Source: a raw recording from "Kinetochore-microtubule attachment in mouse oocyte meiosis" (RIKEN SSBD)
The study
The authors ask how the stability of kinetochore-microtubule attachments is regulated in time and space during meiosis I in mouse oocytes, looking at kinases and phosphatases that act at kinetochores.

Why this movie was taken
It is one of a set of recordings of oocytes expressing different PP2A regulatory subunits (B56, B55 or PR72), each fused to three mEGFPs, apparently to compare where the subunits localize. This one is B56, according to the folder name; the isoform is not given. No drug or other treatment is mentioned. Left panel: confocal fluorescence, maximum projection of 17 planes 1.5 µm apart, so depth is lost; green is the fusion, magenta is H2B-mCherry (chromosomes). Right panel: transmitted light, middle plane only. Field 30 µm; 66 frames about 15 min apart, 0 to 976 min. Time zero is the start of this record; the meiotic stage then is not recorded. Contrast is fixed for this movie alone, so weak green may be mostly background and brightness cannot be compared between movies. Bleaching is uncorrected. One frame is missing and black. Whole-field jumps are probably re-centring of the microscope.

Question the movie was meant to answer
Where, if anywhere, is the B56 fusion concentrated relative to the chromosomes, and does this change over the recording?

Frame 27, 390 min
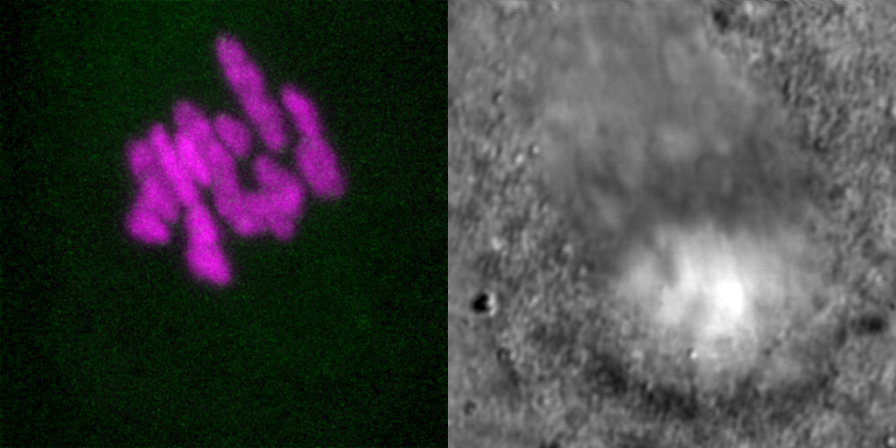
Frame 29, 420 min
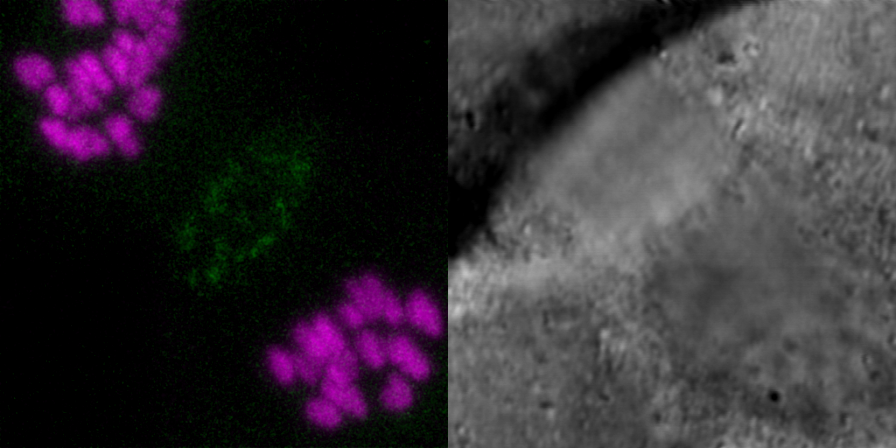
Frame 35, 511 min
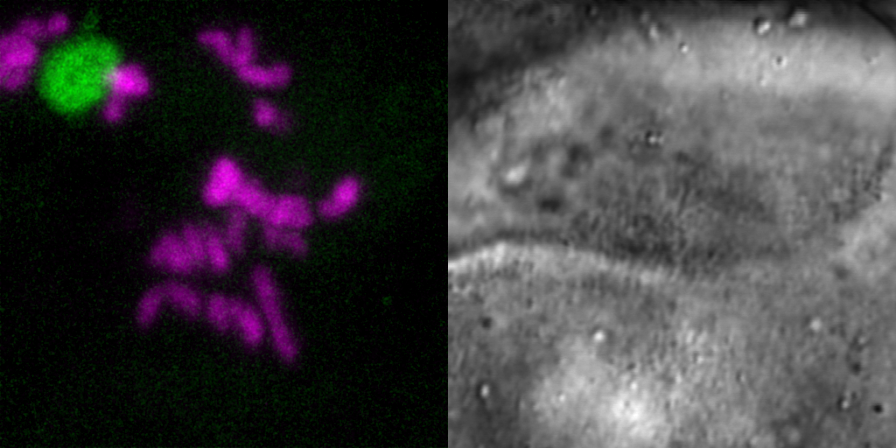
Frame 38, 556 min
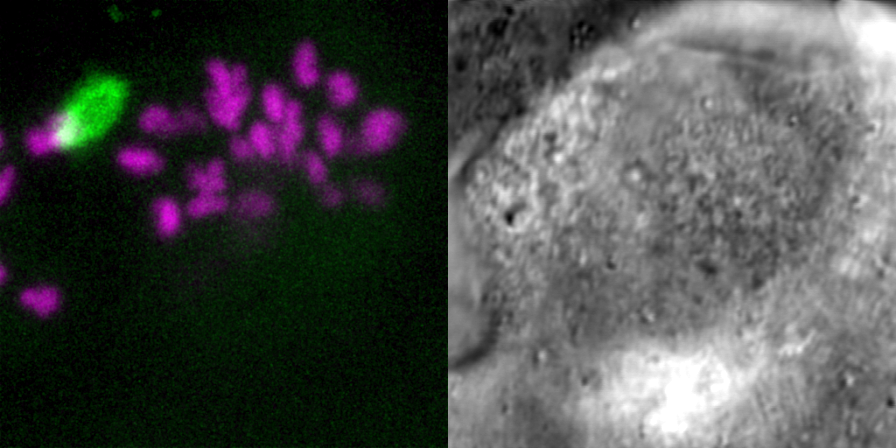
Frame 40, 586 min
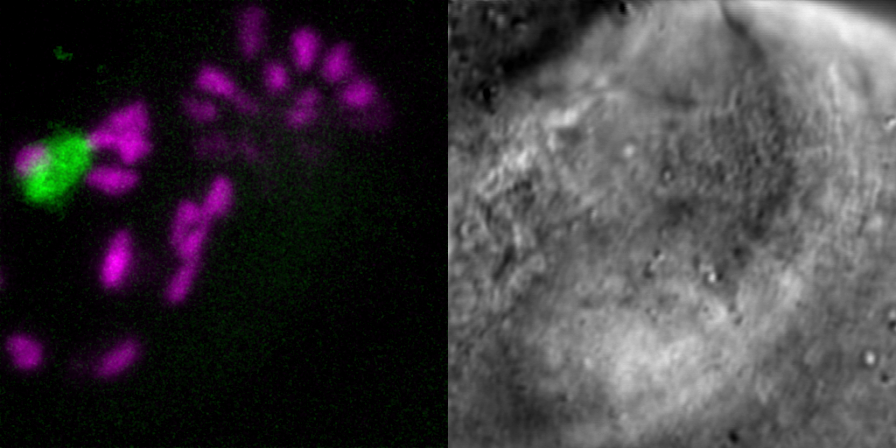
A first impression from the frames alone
The B56 midbody disc has two levels of signal: a bright narrow plate with a dimmer one-sided crescent or halo. Seen: at 435 min an intense bar has a dimmer bulge on one long side only. At 465 min a bright bar crosses a dimmer round patch. By 511 min the patch looks nearly even. Tilt of a uniform thin disc would not readily give both a sharp bright bar and a one-sided halo. Inference: this could be a curved plate or cap, or two B56 pools, one on the antiparallel overlap and one in surrounding midbody matrix. Mouse oocyte midbodies are known to form an asymmetric, cap-like structure facing the polar body, so B56 may mark part of that polarity. Motion or rotation during stack acquisition is the main alternative.

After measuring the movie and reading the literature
Egg-polar body bridge: bright band within dimmer patch
In one mouse oocyte the tagged phosphatase subunit PP2A-B56 forms a bright band within a dimmer patch at the bridge to the polar body for five frames, and in two of three sister oocytes it forms a visibly curved plate, but flattened image stacks cannot tell whether the band in the first oocyte comes from uneven labelling, curvature or sampling.

The test that would decide this, looking at single z planes, could not be run: only flattened stacks exist. Fits of simulated shapes came out against my first reading, a uniform cup, in four of six frames of the main movie.

What is seen. As a mouse oocyte expels its polar body, its tagged B56 subunit appears as specks at the spindle midzone (420 min) and then as an intense plate at the bridge. In five of five frames from 435 to 496 min the plate shows a band about 1-1.6 um wide within a dimmer patch, and by 511 min it is nearly even. The patch is one-sided in two of the five frames and two-sided at 465 min. Ten to thirteen percent of the object's pixels are saturated in the first four frames, so detail is lost in the brightest part.

Does it repeat? In two of three sister oocytes the plate is visibly curved: a crescent with a dim hollow in L25, an arc and then a V in L19, where it sits in a notch between egg and polar body. The third, L24, has a faint straight plate. A cup fits better than a flat disc in nine of ten frames from the two curved cases. The same fit told known discs from known cups in 20 of 20 simulations.

Could the projection have made it? Possibly, in the main movie. A maximum projection makes steep parts of a uniform sheet brighter, and planes 1.5 um apart can print a stripe on a thin tilted disc. So the first reader's argument against a tilted disc is too strong. There, a cup is clearly favoured in only one of six frames. A denser plate in dimmer material fits best or within 0.003 of best in all six, beyond simulated discs and cups. But that model is the most flexible, and it also wins at 511 min when no band is visible. Two densities are therefore the leading reading at about 45%, inferred rather than shown. What a second pool would contain is untested. An arc or V is hard to produce from a flat plate, so curvature in L19 is the firmest shape result.

Context. A cap of MKLP1 and RACGAP1 bulging toward the polar body is known in mouse oocytes (PMC10654508), and a B56 subunit is known at the HeLa midbody bulge with RACGAP1 (PMC5586252). Curved B56 plates in two oocytes agree with both, but no cap marker is present and the polarity is contrary in the main movie's first two frames. An L19 arc about five hours after anaphase, longer than the MKLP1 cap lasts, is one oocyte and may be folded membrane. The source paper's text could not be opened.

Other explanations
R1. Uniform curved cup seen tilted, main movie: about 25%. A maximum projection makes its steep side bright. For: f30, +0.077 and +0.066 with two optimiser seeds; f33 weakly, +0.031 and +0.036, between the disc and cup control ranges. Against: f31, f32, f34 are negative with both seeds (-0.012 to -0.050) and f35 -0.056, that is, in the flat-disc range or below. So 1 of 6 frames clearly supports it and 4 of 6 go against. This reverses my first draft's preference.
R2. Uniform flat disc, tilted, with planes 1.5 um apart: about 20%. For: a thin disc can give one stripe with contrast 1.45-1.91 when blur is about 1.1 um and plane phase is right; it ties for best fit in f31 (0.888). So the first reader's statement that tilt could not give a bar is too strong. Against: most settings give 1.23-1.45 or several stripes; it must do so in five successive frames.
R3. Motion or rotation during the stack: about 8%; stack duration unknown, not testable here.
R4. Noise, clipping or bleed-through: under 2%. Other chromosomes in the main movie show no matching green, and clipping reduces contrast.

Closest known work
Nearest: PMC10654508 (opened; Nat Commun 2023). Mouse oocyte midbodies have a MKLP1/RACGAP1 cap bulging toward the polar body, formed by early telophase I and gone by about 2 h 20 min after anaphase onset in the live example; PRC1 and MKLP2 sometimes concave. Same: cell type, stage, curved midbody plate. Differs: no PP2A or B56 in the passages read.
PMC5586252 (opened; Cell Discov 2017). B'gamma1 (a B56 subunit) lies at the dark zone and bulge of the HeLa midbody, like Cyk4/RACGAP1, which binds PP2A-B' after Plk1 phosphorylation. Differs: somatic cells, no cap.
PMC7072534 (opened): review of PP2A-B56 in mouse oocytes; search returned no midbody passage. PMC13689505 (opened): midbody review with the oocyte ring-cap; no PP2A result returned. PMC10602078 (preprint of the cap paper) and PMC7108865 (B56-KIF4A): not opened.
Left as new, as far as these searches go: live B56 signal at a mouse oocyte midbody with a curved form in 2 oocytes.

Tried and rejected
- Uniform cup as the explanation of the main movie: my first choice, lowered after the control fits with known truth and a second optimiser seed went against it in 4 of 6 frames.
- Same polarity in all oocytes: rejected. Convex side faces away from the egg chromosomes in 2 of 3 oocytes with a measurable curve: L19 in 14 measured frames (f32-39, 41-45, 47; at f36 a second group overlapping the plate gives the opposite sign, and egg and polar-body sets mix at f34-35), L25 in 4 frames (f32-35). L25 f36 was flat and f31 has the egg set out of focus, assigned by eye. In the main movie the convex side faces the egg set in f30-31 (cos 1.0, 0.98; depth 0.31 and 0.18 um) and flips in f33-34. Egg and polar-body identity was assigned by me from later frames, not blind.
- Transmitted light as proof of a plate: not above chance except f30.
- Coarse first fit: superseded by checks.
- B55 and PR72 as negative controls: bridge mostly out of field.
- L24: too faint to judge curvature.
- Bright disc end at f37-39: overlaps polar-body chromatin in projection, not the same feature.

